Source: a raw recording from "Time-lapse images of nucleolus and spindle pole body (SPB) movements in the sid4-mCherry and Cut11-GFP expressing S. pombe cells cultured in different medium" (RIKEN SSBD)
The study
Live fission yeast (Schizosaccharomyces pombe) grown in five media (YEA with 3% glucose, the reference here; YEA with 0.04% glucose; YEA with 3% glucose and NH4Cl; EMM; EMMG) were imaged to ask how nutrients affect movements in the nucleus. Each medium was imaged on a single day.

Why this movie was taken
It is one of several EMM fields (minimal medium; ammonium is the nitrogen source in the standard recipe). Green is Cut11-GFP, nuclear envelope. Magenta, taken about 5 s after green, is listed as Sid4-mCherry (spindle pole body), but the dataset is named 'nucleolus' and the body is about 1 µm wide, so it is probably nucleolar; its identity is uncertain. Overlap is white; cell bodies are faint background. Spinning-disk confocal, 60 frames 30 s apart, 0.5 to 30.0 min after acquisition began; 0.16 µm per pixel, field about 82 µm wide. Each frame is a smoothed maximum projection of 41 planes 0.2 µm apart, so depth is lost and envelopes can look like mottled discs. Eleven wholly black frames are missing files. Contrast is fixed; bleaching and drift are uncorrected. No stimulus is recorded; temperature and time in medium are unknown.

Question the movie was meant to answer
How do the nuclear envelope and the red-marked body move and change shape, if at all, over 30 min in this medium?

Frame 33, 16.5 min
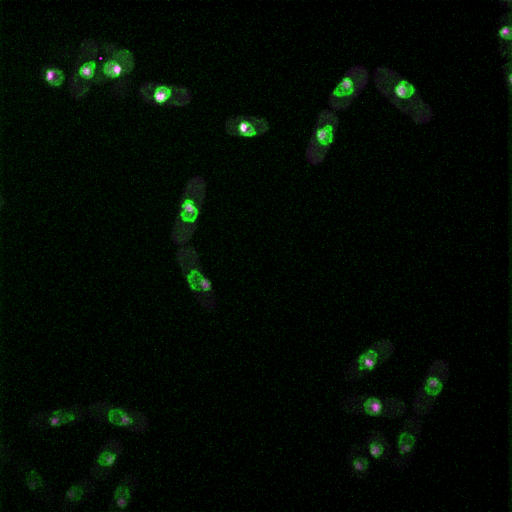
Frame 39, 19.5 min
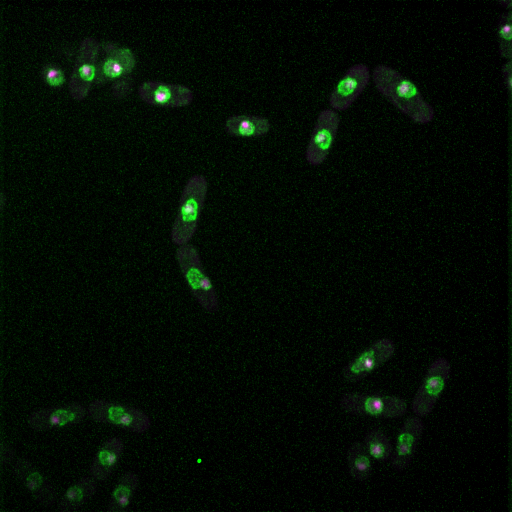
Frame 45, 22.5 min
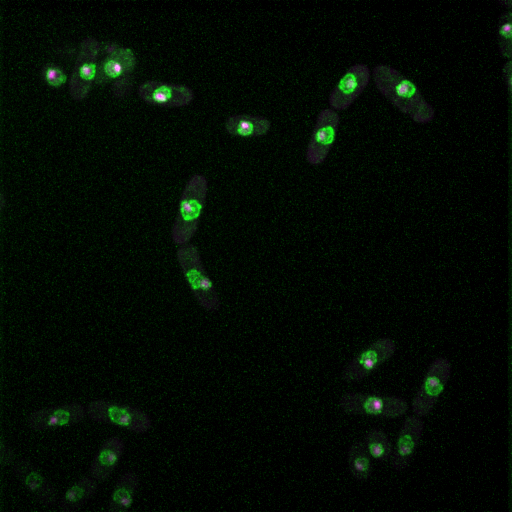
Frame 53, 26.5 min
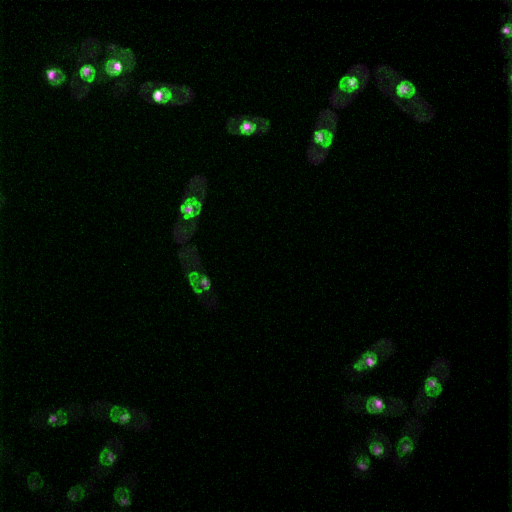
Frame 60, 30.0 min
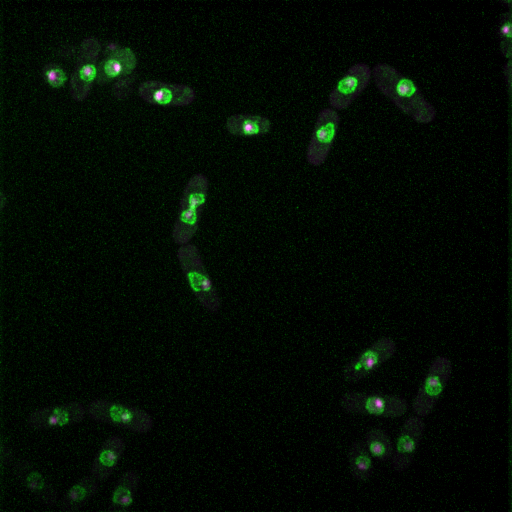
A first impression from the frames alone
A nuclear extension thins to a neck and keeps a bright Cut11 bead at its tip instead of recoiling. Seen: the envelope is drawn toward one cell tip from about 26 min. The main nucleus then rounds up, but by 29.0 to 30.0 min a bright Cut11 bead remains away from it, joined by weaker signal. Earlier extensions of this nucleus retracted as broad tapers. Inference: an attachment site rich in pores or folded membrane may be held by a thin tether, which could retract or be shed. Plain elastic recoil does not predict a retained bead. The movie ends before the outcome.

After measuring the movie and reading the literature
Stretched yeast nucleus briefly keeps a bright tip
In one fission yeast cell a stretched nucleus rounded up but kept a bright knob of envelope outside for the last minute of the movie; in one similar cell the knob merged back, so nothing here shows that a piece is shed.

The tests that would decide this finding could not be run: there are no z planes, microtubule marker, verified pole-body marker or later frames. What follows rests on 2 cells in projected images.

Fission yeast nuclei are normally deformed by the cytoskeleton and recover. In the main movie one nucleus, drawn toward a cell end, rounded up but left a bright Cut11 bead outside. The bead is visible in three frames, nearly still and inside the cell. A clear neck is visible in only one, the last, where signal falls to about a third of the bead peak. A missing frame hides the change from taper to bead.

The contrast with earlier extensions is weaker than the first reader thought. Bright tips also appear around frames 5-6, 11 and 41-45. At frames 41 and 45 they are brighter than the bead at 58-59, and measured neck ratios at 40, 41 and 52 are as low. Only frame 60 stands out in brightness.

The red channel marks a probably nucleolar body, which becomes a dumbbell in a mitotic cell, plus dim nuclear haze. The haze enters the broad extensions and is not visible under the bead. I first read this as contents leaving before envelope, but red near the bead overlaps values before it formed and during plain retraction. That reading is possible, not shown.

One of five other movies gave a repeat. In EMM_field4 a bright tip opposite the nucleolus stands off on a neck at frame 51 and is broadly joined at 52. It is intermittent and shifts position, so a fixed anchor is not supported there. But it shows that a bead on a neck can rejoin the nucleus. The outcome in the main cell is unknown. Many other beads belonged to division bridges or envelope by the nucleolus. The detector was tuned on the target, so there is no rate and no comparison of media.

A brief stage of ordinary deformation is the best reading, about 60%. Maximum projection of a tilted or folded taper could make the same picture and is the main rival. Mitotic Cut11 recruitment could explain the longer repeat cell, less well the 9.8 um main cell. Shedding is not seen. Force and attachment are untested; position suggests the pole body, but pores are reported sparse there.

The nearest paper opened, PMC4490570, reports microtubule-driven deformation, elastic recovery and drug-induced tubules. At most, a bead-tipped extension in untreated cells is left as new. The record reports none of this, and no source paper was found.

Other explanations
1. Projection: a broad or folded taper tilted in depth, its edge overlapping into a dot (about 17%). For: every frame is a smoothed maximum projection of 41 planes; neck, brightness and red measures do not separate the bead from earlier tapers except at frame 60. Against: gap visible in frame 60 and similar in EMM_field4 frame 51.
2. Cut11 gathering at the pole body at mitotic entry (about 13%). For: Cut11-GFP there marks mitotic entry; spot opposite the nucleolus; repeat cell is 13.6 um long. Against: main cell is only 9.8 um, and tip spots come and go from frame 5. May fit the repeat cell.
3. Shedding or nucleophagy-like budding (about 7%). For: protrusions detach in nitrogen-starved cells. Against: EMM has ammonium by the standard recipe; no release seen; the repeat re-merges. The main outcome is unseen.
4. Mitotic bridge remnant (about 1%). For: beads persist on collapsed bridges in EMM_field4, and probably in 3YEA_field9. Against: the target extension is drawn from a single nucleus.
5. Noise, hot pixel or object outside the cell (about 2%). Against: multi-pixel bead in three frames, inside the cell outline.

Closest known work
Nearest: PMC4490570 (opened, passages read), Schreiner 2015. Same: Cut11-GFP, S. pombe, interphase, microtubule-driven envelope fluctuations, elastic in wild type and longer-lived without inner-membrane tethers; envelope tubules in wild type after TSA, lost on microtubule removal. Differs: YE5S, 2.5 s for 5 min; no bead-tipped neck in untreated wild type in the passages read. Left as new at most: a bead-tipped extension in untreated cells, with rejoining seen in 1 of 2 cells.
PMC6829894 (opened, passages read): review; deformation strongest near the pole body, elastic recovery, lasting in lem2 ima1 mutants.
PMC13201548 (opened, passages read): nucleophagy; envelope protrusions that detach under nitrogen starvation, or fail to with enhanced chromatin tethering. Differs: starvation, Bqt4/Atg8/Npr1 markers.
PMC8967992 (opened, passages read): pores reduced over nucleolus and around the pole body; clusters near pole bodies in mitosis; bridge pores with Cut11.
PMC8015250 (opened, passages read): notes microtubule-dependent envelope deformation; its subject is slow microtubule-independent nuclear movement.
PMC1993828 (not opened; abstract opening only): vesicle-like mechanics of abnormal nuclear shapes driven by intranuclear microtubules.

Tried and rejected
First detector mostly found neighbouring nuclei. The second missed the target, so its blanks were discarded. The third, tuned on the target and run on six movies, recovered the target in 3 frames within 56-60 but not frame 58, and the EMM_field4 case in 2 frames (52-53), not at its clearest neck (51); counts are not rates. The a check line profile missed the bead at 58-59. The a check mirror control fell on background outside the cell and is not used. A check tip picks are wrong at frame 50 and not at the outer tip at 54. A check neck ratios (0.43 at frame 51, 0.34 at 56) do not show the neck: they include internal dark patches. The emptied-bead reading was dropped as a claim because red at frames 52, 56 and 42-44 overlaps that at 58-59. EMM_field4 bead strings are division-bridge remnants, as probably is the 3YEA_field9 bead.

